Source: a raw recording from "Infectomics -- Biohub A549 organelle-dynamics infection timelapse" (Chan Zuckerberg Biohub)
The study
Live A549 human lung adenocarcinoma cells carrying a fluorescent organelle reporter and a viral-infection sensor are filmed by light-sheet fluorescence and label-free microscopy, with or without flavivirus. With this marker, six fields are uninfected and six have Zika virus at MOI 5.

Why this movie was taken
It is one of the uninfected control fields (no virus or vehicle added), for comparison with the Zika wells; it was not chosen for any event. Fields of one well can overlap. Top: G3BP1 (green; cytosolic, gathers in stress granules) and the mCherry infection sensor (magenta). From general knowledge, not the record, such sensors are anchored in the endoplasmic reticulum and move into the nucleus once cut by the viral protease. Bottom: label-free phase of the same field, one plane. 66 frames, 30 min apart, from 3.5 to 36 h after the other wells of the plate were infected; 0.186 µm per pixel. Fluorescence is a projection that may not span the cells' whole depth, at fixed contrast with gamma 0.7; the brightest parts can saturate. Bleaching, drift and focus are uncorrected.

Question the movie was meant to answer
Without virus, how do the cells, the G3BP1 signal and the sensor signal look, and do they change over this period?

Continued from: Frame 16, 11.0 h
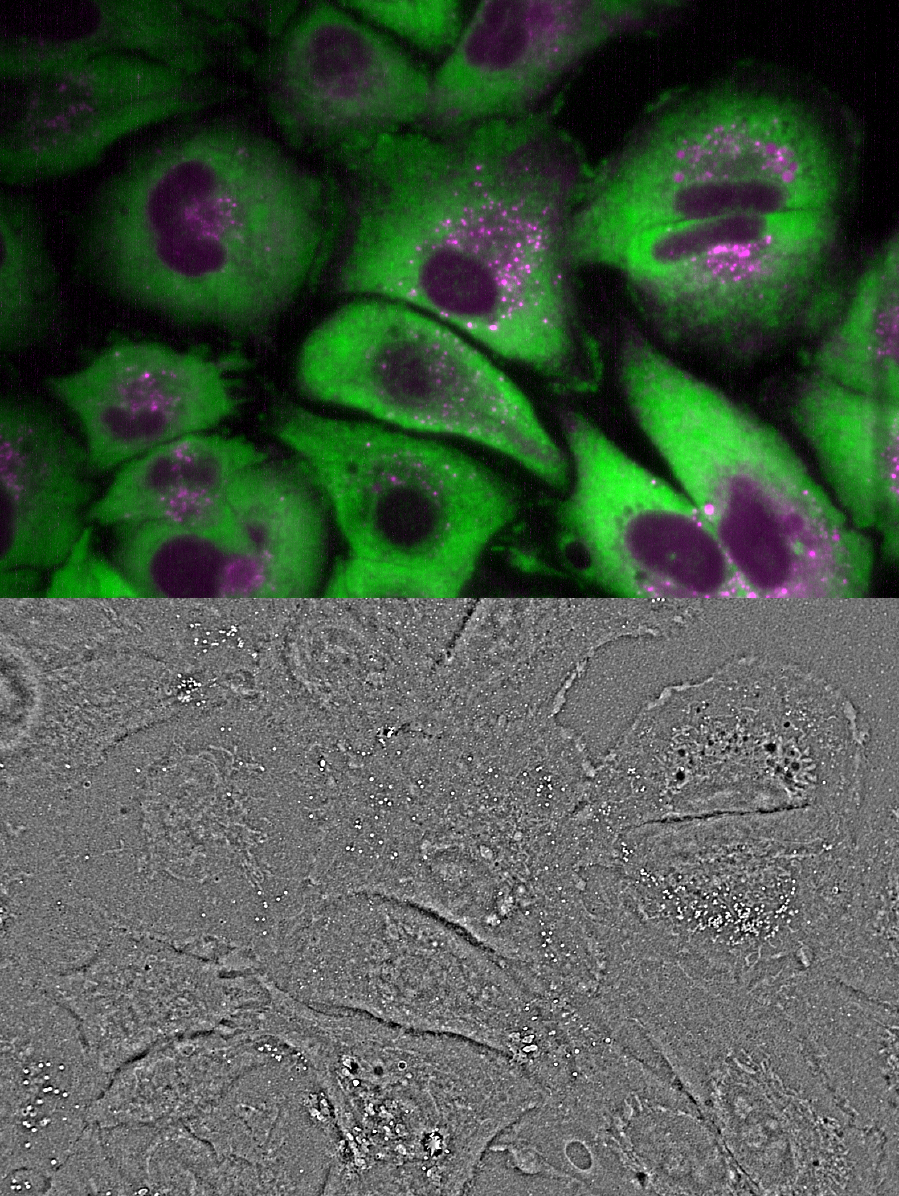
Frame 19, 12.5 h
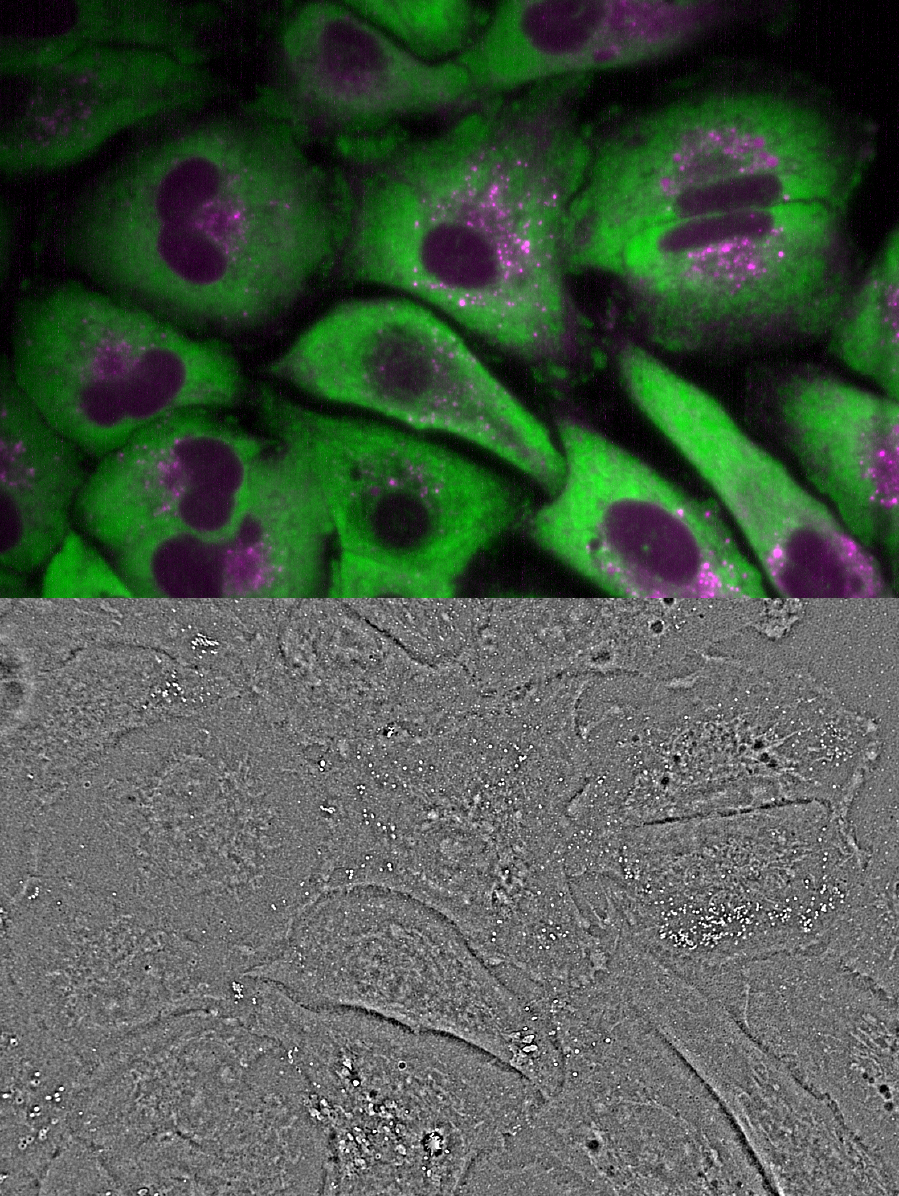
The new daughters are settling into interphase. By 11.5 h they have lost their spiky outlines and spread, and by 12.5 h their nuclei have enlarged several-fold into bilobed shapes, as expected when chromatin decondenses and the re-formed envelope imports proteins. Sensor puncta sit in or beside each nuclear notch, so a centrosome–Golgi region may indent these nuclei too. The sensor inside them stays faint.

The two abutting cells nearest the pair's inner sister are parting: one spreads, while its neighbour narrows into a strip and its nucleus moves away, opening a gap by 12.5 h. At 11.0 h a vacuole about 5 µm wide lies in the spreading cell's ragged margin; half an hour later it is smaller and beside the nucleus, then shrinks further. Macropinocytosis fits this sequence well.

In the inner sister, sensor puncta disperse and refractile granules shift back outward, so the gathering at 9.5 h was temporary. G3BP1 remains granule-free.

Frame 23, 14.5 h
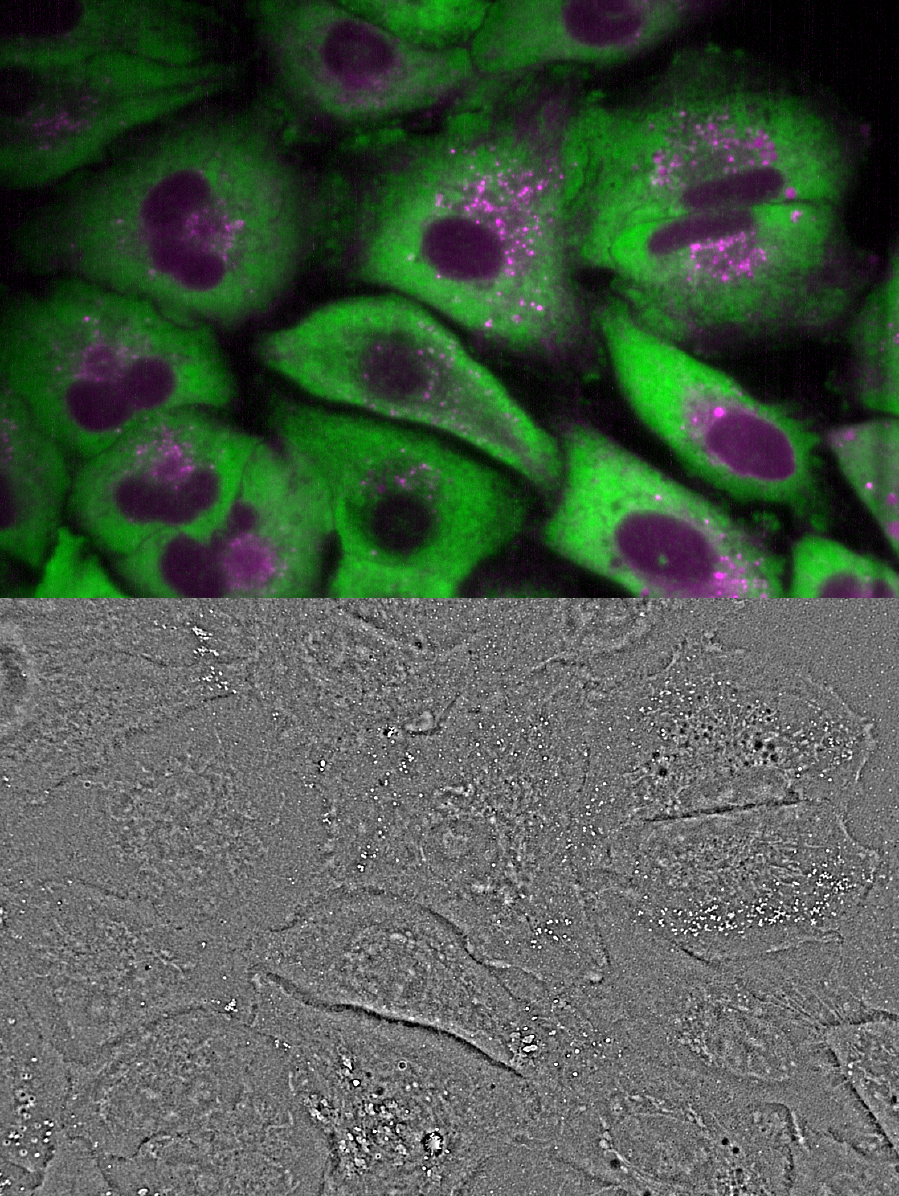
The strip-shaped cell that had parted from its neighbour divides along its long axis. At 12.5 h its nucleus still excludes G3BP1; by 13.0 h the body has rounded into a teardrop on a thin tether, with no nuclear outline and a faint G3BP1-poor band across it, probably the metaphase plate. By 13.5 h there are two daughters with small nuclei, which swell over the next hour. One stays compact, while the other respreads up the mother's old track toward the inner sister. Retained adhesions along the tether probably guide it, as mitotic retraction fibres do in other cells.

Most large sensor puncta go to the compact daughter, matching their one-sided clustering at 13.0 h; vesicles have no strict counting mechanism. Sensor signal over the forming nuclei may be mitotic mixing or overlying ER.

Below the horseshoe-nucleus cell, a notched nucleus turns roughly a quarter-circle with its puncta still in the notch, supporting the centrosome–Golgi idea. G3BP1 forms no clear granules.

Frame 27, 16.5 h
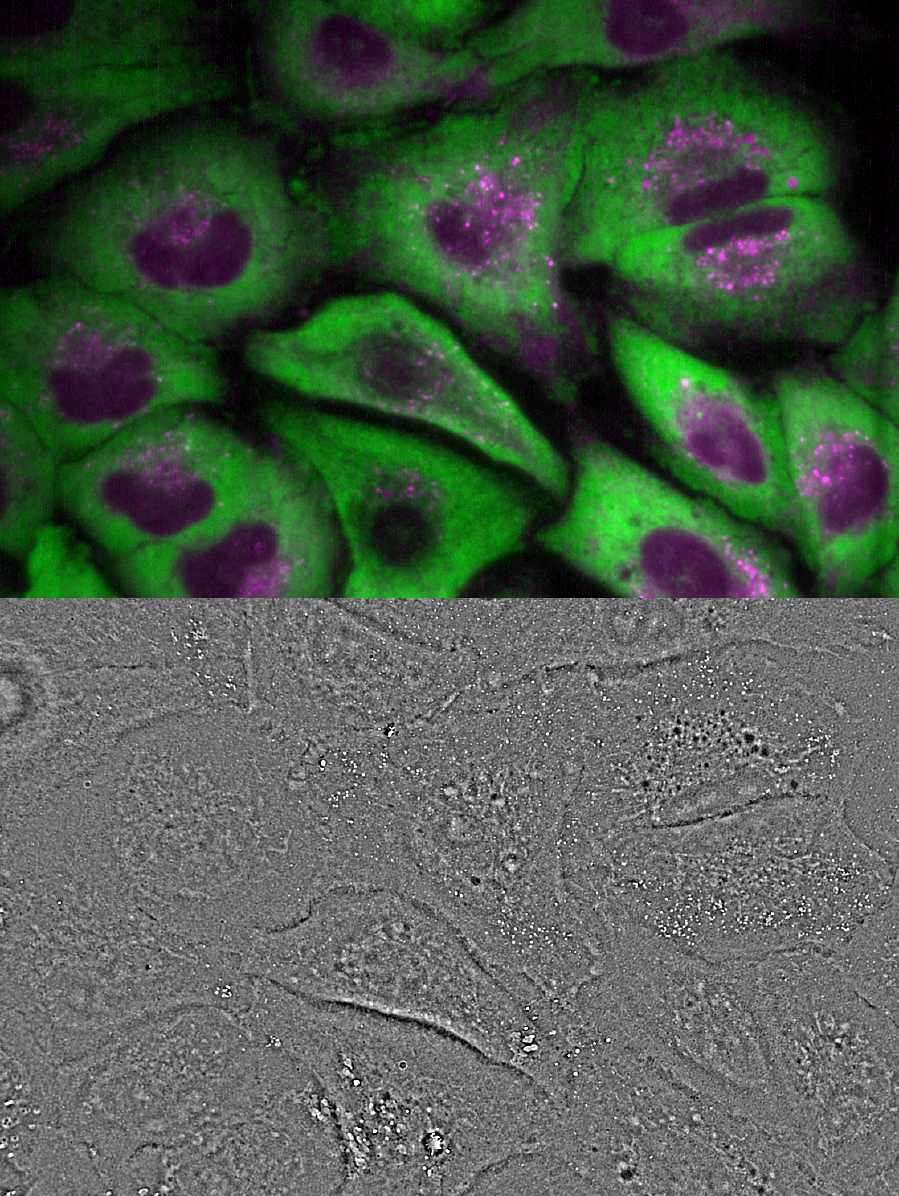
The sheet is closing its gaps, and crowding and organelle traffic are reshaping its nuclei. A neighbouring cell crawls in beside the elongated cell below the inner sister: its straight leading edge first bears fine fibres, then it extends a point and fills the gap by 16.0 h. Over the same frames the elongated cell's nucleus goes from oval to tapered, perhaps squeezed by the contact. Sensor haze spreads partly over this nucleus, but its patchiness fits overlying ER or vesicles better than cleaved, diffuse mCherry.

The horseshoe nucleus turns steadily through about a quarter-circle, keeping its puncta in the notch. This second such rotation strengthens the idea that nucleus and centrosome–Golgi region are coupled, probably by dynein and microtubules. In the central spreading cell, scattered puncta gather against and over a nucleus that becomes dented.

The sisters' nuclei slide past each other along their boundary, as expected for separate cells. G3BP1 remains granule-free.

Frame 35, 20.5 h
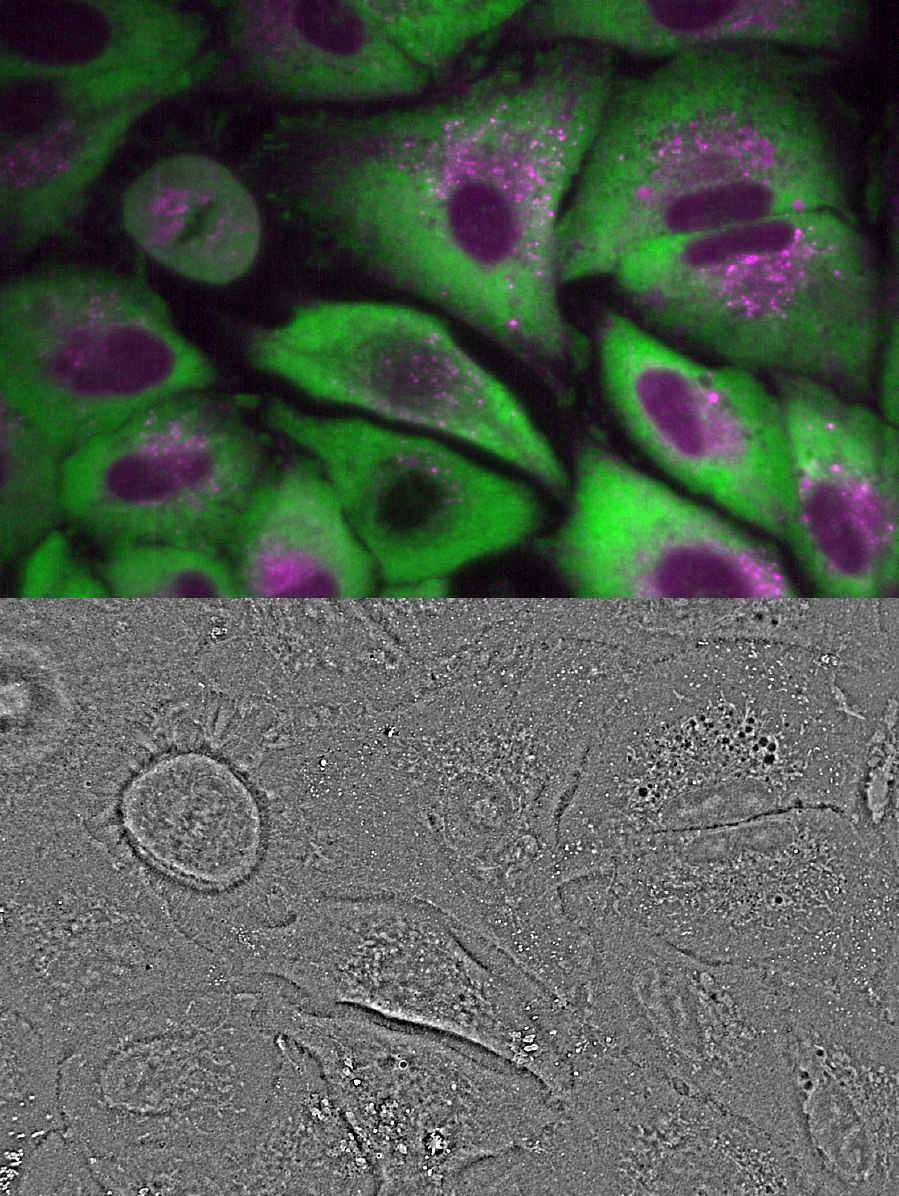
The broad cell with the horseshoe nucleus has entered mitosis. It is still flat with a clear nucleus at 20.0 h, then half an hour later it is a smooth ball tethered by radiating retraction fibres. G3BP1 has flooded the former nuclear area except for a short slit, probably chromosomes on the metaphase plate. Sensor puncta lie on both sides of the slit, supporting the idea that these vesicles follow spindle poles. At the lower edge, another cell rounds by 18.5 h and is respreading by 19.0 h, probably as two daughters, though part lies outside the field.

Among interphase cells, the central spreading cell pulls in a thin, G3BP1-poor margin, while its dented nucleus becomes a smooth oval and its puncta loosen. Two notched nuclei nearby also become oval. Indentation therefore seems reversible, perhaps as centrosome-directed forces relax, although rotation could hide a notch.

G3BP1 forms no clear granules, including in mitosis, and the interphase nuclear sensor stays faint.

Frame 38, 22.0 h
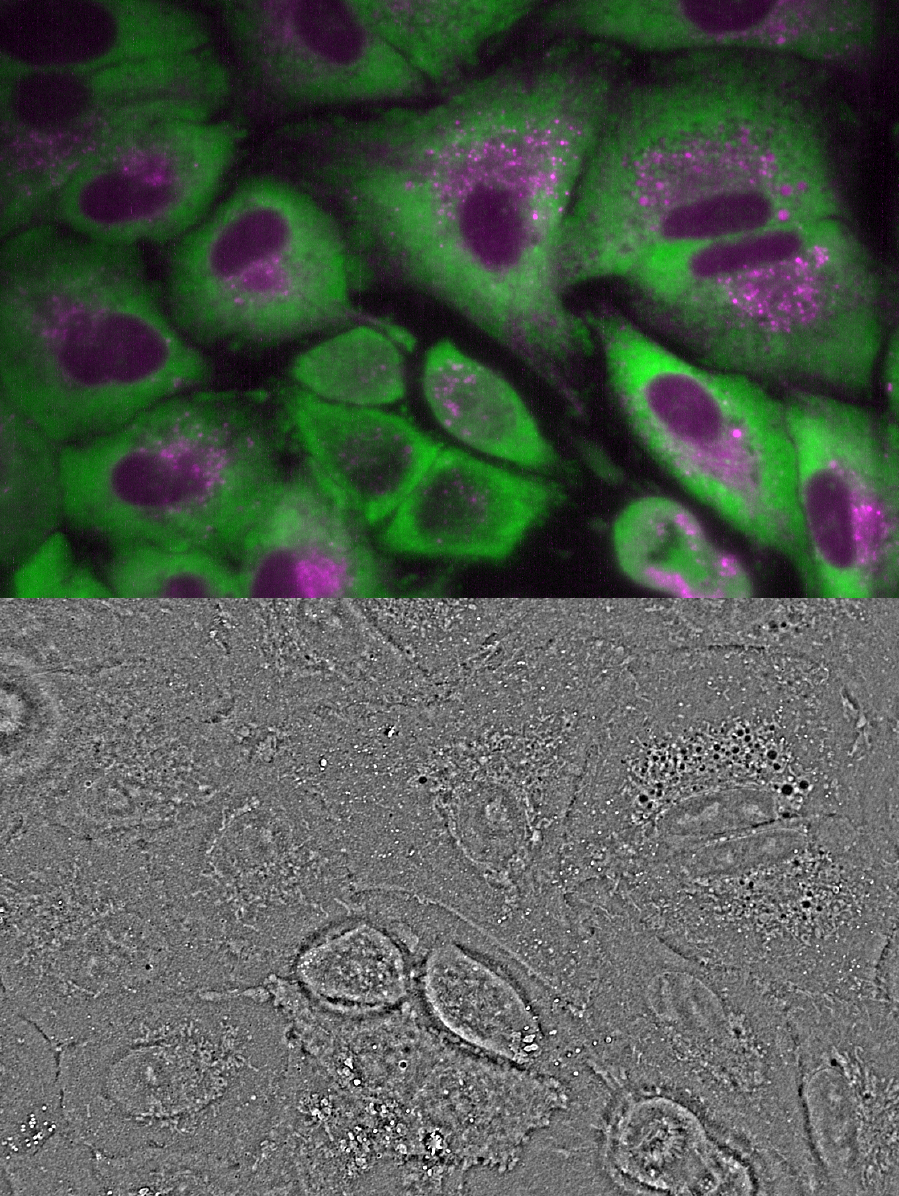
A run of divisions sweeps through neighbouring cells, without triggering either readout. The horseshoe-nucleus cell completes its division: by 21.0 h it is two daughters with small nuclei, which enlarge and become smooth by 22.0 h as sensor puncta gather beside them. The daughters have no horseshoe, so that shape was not simply inherited.

Below, a cell still flat at 20.5 h rounds up by 21.0 h and is two angular daughters half an hour later, respreading over G3BP1-bearing remnants of its old footprint. The spindle-shaped cell above follows: its nuclear outline is gone at 21.5 h, and two compact daughters lie apart by 22.0 h. Most of its puncta go to one daughter, matching their earlier one-sided position and again suggesting inheritance by location.

Near the lower edge, another cell rounds with an irregular, branched G3BP1-free area, probably chromosomes. A tilted plate or multipolar spindle could explain it. G3BP1 forms no clear granules, and the new nuclei hold little sensor.

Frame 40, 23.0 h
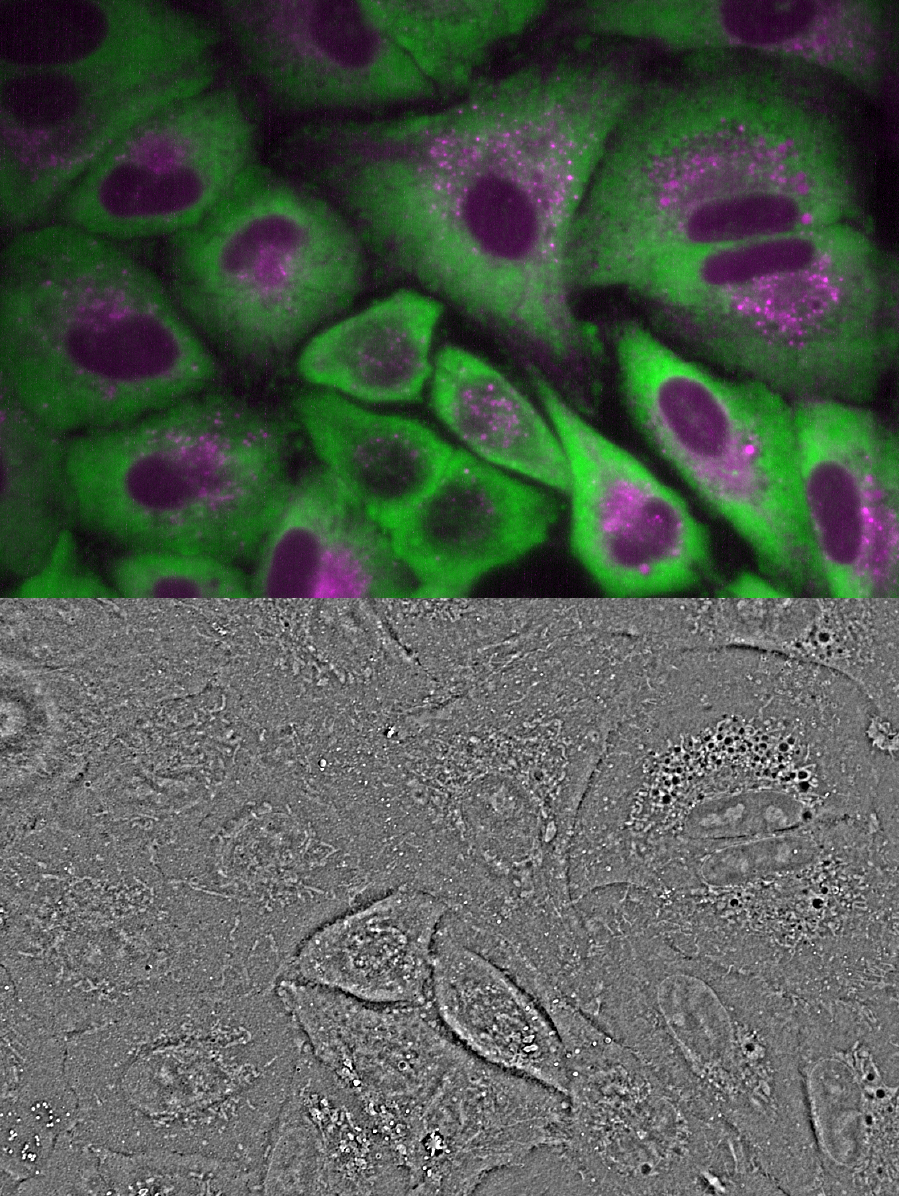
The irregular mitotic cell near the lower edge has left metaphase and divided. By 22.5 h one daughter has respread upward and part of another cell, probably its sister, remains at the field edge. The visible daughter draws into a long point beside its neighbour by 23.0 h, over a track where G3BP1-bearing remnants lay at 22.0 h, so retained adhesions probably guide it again. It has reassembled one lobed nucleus, which enlarges within half an hour. I see no third daughter, which makes a tilted plate likelier than a multipolar spindle, although the hidden part leaves this open.

The compact daughters of the spindle-shaped cell become angular and meet. Their nuclei again exclude G3BP1 as puncta gather centrally in one of them.

Two smooth nuclei, probably in the horseshoe-nucleus cell's daughters, become indented beside their puncta, suggesting that each daughter can form the notch anew. G3BP1 stays granule-free, and sensor over the newest nuclei is patchy, fitting overlying vesicles better than cleavage.

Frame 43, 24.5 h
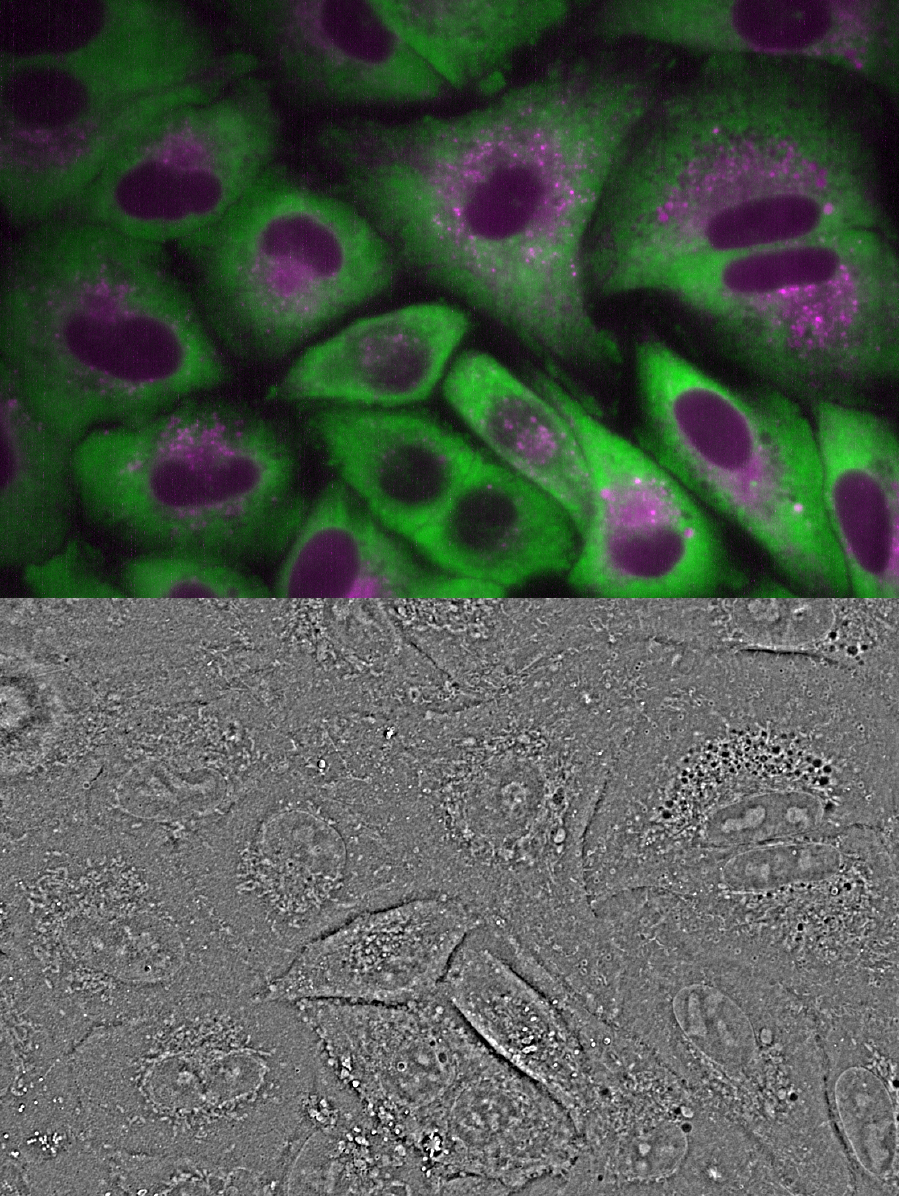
The youngest cells are settling into interphase, and no new division appears. In the lower pair of angular sisters, the hazy nuclei become crisp, round, G3BP1-excluding discs, and nucleoli emerge in phase, probably as the nuclei finish rebuilding and the cells flatten. Both nuclei carry less sensor signal than their neighbours', perhaps because the sisters inherited low expression. Their thicker neighbours elongate, but one still has puncta overlying its nucleus.

The pointed daughter, born near the lower edge, polarises: scattered puncta gather on the tapered side of its nucleus, which becomes a smooth cap at the opposite end. That fits a centrosome–Golgi region facing the protrusion.

In the lower cell on the far side, puncta shift from beside the nucleus to above it as that oval nucleus lengthens and becomes notched there. The round cell above it partly loses its notch over the same period, supporting reversible, cell-by-cell indentation. The central cell's puncta draw into a ring around its turning nucleus. G3BP1 remains granule-free, and no nucleus gains sensor.

